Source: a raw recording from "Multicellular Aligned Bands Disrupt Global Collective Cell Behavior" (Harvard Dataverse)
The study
The authors confine primary pig aortic valve interstitial cells to circular collagen islands, nominally 400 µm across, microcontact-printed on soft (about 20 kPa) polyacrylamide gels, and study collective cell behaviour. Cell type is inferred from the paper; the files are unlabelled.

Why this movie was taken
It is one of a series of untreated islands imaged about daily on culture days 1-4, in standard medium (DMEM, 10% FBS). Other experiments in the archive used time-lapse or calcium depletion; neither applies here. Islands 12-1 and 12-2 were cropped from one camera field. Grey is 10x phase contrast, with no fluorescent marker shown; about 1 µm per pixel (inferred). Four single frames: day 1 (0.0 h, about 24 h after seeding), day 2 (27.5 h), day 3 (50.8 h) and day 4 (80.1 h). Per the paper, medium was changed every 48 h and a caspase dye (not shown) was added before imaging. Single cells cannot be followed between frames. The island was relocated and cropped each day, so focus, contrast and position vary; black margins lie outside the camera field. Each frame was divided by its smoothed background, then given one fixed contrast, so overall brightness is not comparable between days.

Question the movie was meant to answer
How are cells on a confined circular island arranged on each culture day, and what, if anything, changes between days?

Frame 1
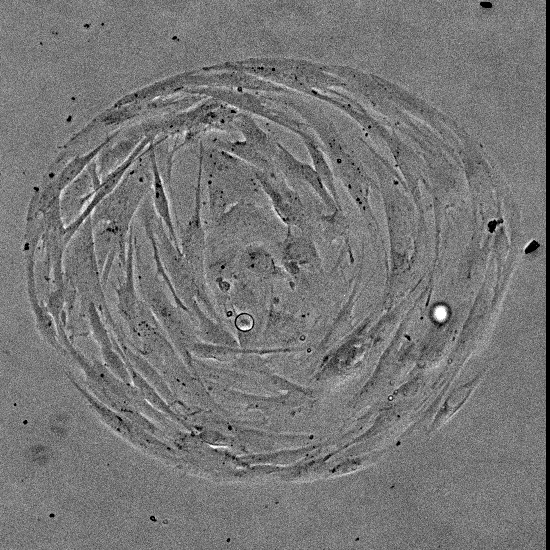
Aortic valve interstitial cells are the fibroblast-like cells that maintain the valve leaflet's matrix. They grip collagen through integrins, pull on it with actomyosin, and can become more contractile myofibroblasts on stiff substrates. Here they can attach only to the printed collagen disc, because bare polyacrylamide resists adhesion, so the sheet has a fixed adhesive boundary and pulls against a gel that yields. In other confined spindle-cell layers, edge cells align along the boundary and neighbours copy them by crowding and contact, leaving the centre unable to satisfy every direction at once. The daily series asks whether this order persists, tightens or breaks down as cells divide, contract or die.

About a day after seeding, the cells have already spread into a thin, nearly continuous sheet. Long, slender cells follow the rim in overlapping arcs, while inner cells are less ordered: several run steeply across the left interior, and the centre holds flatter, poorly outlined cells. Narrow gaps between cells on the upper left suggest that packing is incomplete. At the lower right, one spindle cell lies along the outermost margin, still parallel to it. A bright, round body nearby is probably a rounded cell, either dividing, dying or loosely attached; phase contrast alone cannot say which.

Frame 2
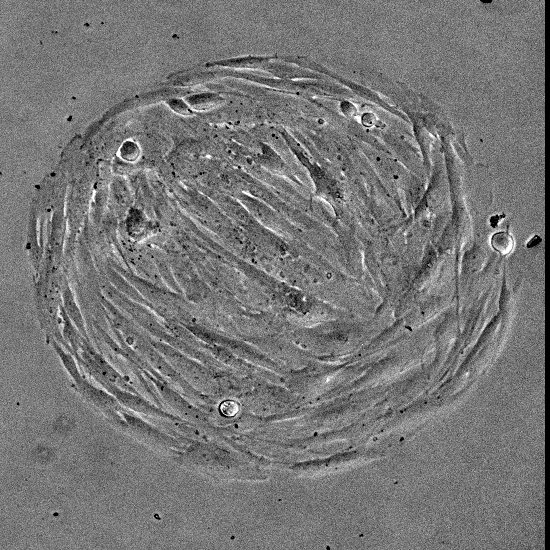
The interior cells have now organised into a shared direction, so the island resembles a crowded nematic sheet. Where the centre held flat, poorly outlined cells, slender cells now run side by side from upper left to lower right, while rim cells still follow the boundary. The two orders clash at the lower right, where central cells meet curving rim cells at a steep angle. In other spindle-cell layers on discs, this mismatch gathers into two half-integer defects; this may be one.

The upper-left gaps have closed, consistent with growth in cell number or spreading. Two adjacent oval cells near the upper-left rim could be new daughters, but the several rounded cells could be dividing or dying.

On the right, the sheet's margin has withdrawn inward by tens of micrometres, leaving a rounded cell near the former edge. Contractile tension probably overcame local adhesion there, although cell loss could also have moved the margin.

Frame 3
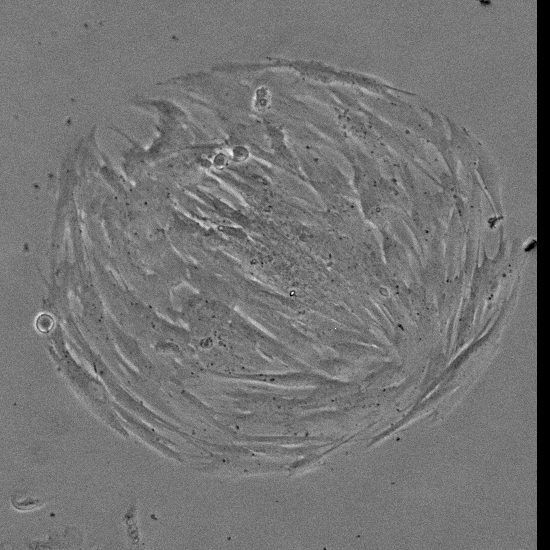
The sheet's interior cells align further along the axis they already shared, while the pattern where they meet the rim is remodelled. Toward the lower right, central cells now fan into a smooth, poorly outlined patch with rim cells wrapped around it. Cell orientation turns by half a turn around this patch, as at a half-integer defect, and its centre lies about 65 µm nearer the rim than at 27.5 h.

At the opposite, upper-left end of the axis, the once continuous rim has opened into a concave notch of apparently bare gel, about 45 µm across, edged by short, angular cells. Interior cells there now run out toward the free edge rather than meeting a closed rim, so the half-turn of orientation found near that end at 27.5 h is gone. An inward-curving edge between anchored points suggests a contractile sheet pulling off its collagen, and the left margin has also drawn in by about 30 µm. Local cell death or collagen loss could do the same; a granular body near the top may be a dying cell.

On the right, cells have re-extended to debris that lay outside the sheet at 27.5 h, leaving an oval gap near the margin. The earlier withdrawal there was therefore reversible, not lasting detachment. Adhesion and tension probably compete locally, without uniform shrinkage.

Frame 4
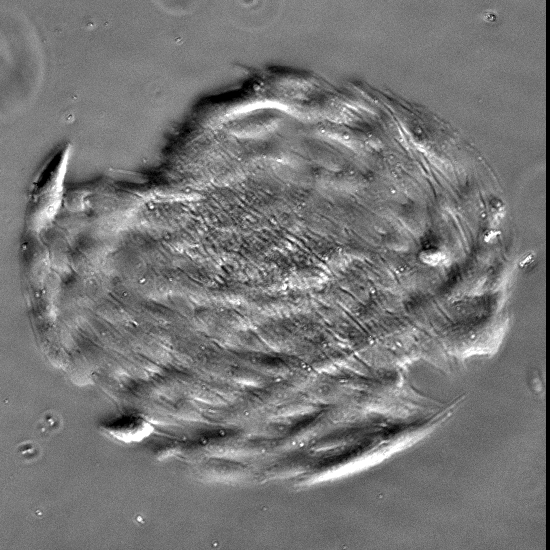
The sheet has lost its closed rim and is pulling inward, most strongly at the two ends of the shared interior axis. At the upper-left end, the notch seen at 50.8 h has widened at least threefold into a smooth, concave bay nearly 200 µm across where it meets the old outline, flanked by a pointed cell bundle still holding on at the left margin. At the lower-right end the rim is now broken, and the gap reaches in to about where the fan of cells converged at 50.8 h. One severed-looking end tapers to a free tip, and thin strands bridge bare gel. A third, smaller break at the lower-left rim lies well off the axis, so rim loss is not confined to the axis ends.

Interior alignment survives on the same axis. Fine parallel striations, fainter at 50.8 h, may be cell bundles, tension folds or both. Failure at both ends fits aligned cells contracting along one axis and concentrating load near possible defects, until adhesions or cell-cell contacts gave way. Local death or collagen loss remains possible. The strong edge relief is weak evidence for thickening or lifting, because debris on the gel also changed from dark to bright.

Measured against debris fixed to the gel, the left margin lies about 30 µm farther out again, on its original line, so its earlier inward shift was not steady shrinkage.

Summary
Valve interstitial cells hold collagen through integrins and pull on it, and on each other, with actomyosin. The printed disc confines them, so alignment, crowding and tension share one boundary. At 0 h (culture day 1), slender cells ringed the rim around a flatter, disordered centre with a few gaps. By 27.5 h the gaps had closed and interior cells shared one diagonal direction, still ringed by rim cells, while the right margin had withdrawn by about 36 µm. At 50.8 h (labelled 53 h), that margin had re-extended almost to its first outline. Interior cells were more tightly aligned and fanned out where they met the lower-right rim, and a notch opened at the opposite end of the axis. By 80.1 h the notch was a deep bay and the lower-right rim had broken, with a smaller break at the lower left, yet interior alignment survived. Contraction outpacing adhesion is the likeliest cause. Cell death, collagen loss or handling at medium change could contribute, and no frame shows force or adhesion directly.

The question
Largely answered for arrangement, not for cause. On day 1 (0 h), cells formed a thin layer, circumferential at the rim and less ordered inside. On day 2 (27.5 h), the layer was more continuous, with a diagonal interior inside a circumferential rim. Day 3 (50.8 h) kept that pattern, with a fan at one end and a notch at the other. On day 4 (80.1 h), the sheet was aligned but broken at its edge; thickening or lifting there is uncertain, because optical contrast changed for debris too. Interior order (0 random, 1 perfect, within 100 µm of the centre) rose from about 0.5 to 0.9 to nearly 1 over days 1-3. Three other untreated islands from the series also had strongly aligned interiors by day 2 and lost rim by day 4, so neither change is peculiar to this island. Their timing varied: one was already aligned on day 1 and shrank to a dumbbell-shaped strip by day 4. Causes, and order within each day, remain open.

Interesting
The two largest edge failures lie within about 15° of the interior axis. In other spindle-cell discs, two half-integer defects form (PMC8767198). Here one lay at the lower right at 27.5 h, sat about 65 µm nearer the rim at 50.8 h, and was close to the inner edge of the 80.1 h break. Two sister islands also lost rim at both ends of their interior axis. Alignment or defects may therefore focus tension. In epithelial sheets on soft gels, holes have been linked to defects (reviewed in PMC13469578). Confidence is moderate for the location, low for the mechanism: the smaller lower-left break lies off the axis. Map orientation on day 2 across many islands, test whether it predicts failure, and add traction microscopy with and without blebbistatin.

The right margin withdrew by 27.5 h and re-extended by 50.8 h, and the left margin withdrew about 30 µm by 50.8 h and was back by 80.1 h, so usable collagen probably remained at both. By contrast, the upper-left opening grew. Confidence is moderate for the recoveries, low for their cause. Time-lapse on fluorescent collagen would separate cell detachment from ligand loss.

Fine parallel striations cross the interior at 80.1 h, along the axis of fainter ones at 50.8 h. They could be aligned stress fibres, deposited matrix or tension folds. Confidence is low, since optical contrast changed. Phalloidin and fibronectin staining with confocal sections would distinguish these; relaxing myosin should flatten tension folds but leave matrix fibres.

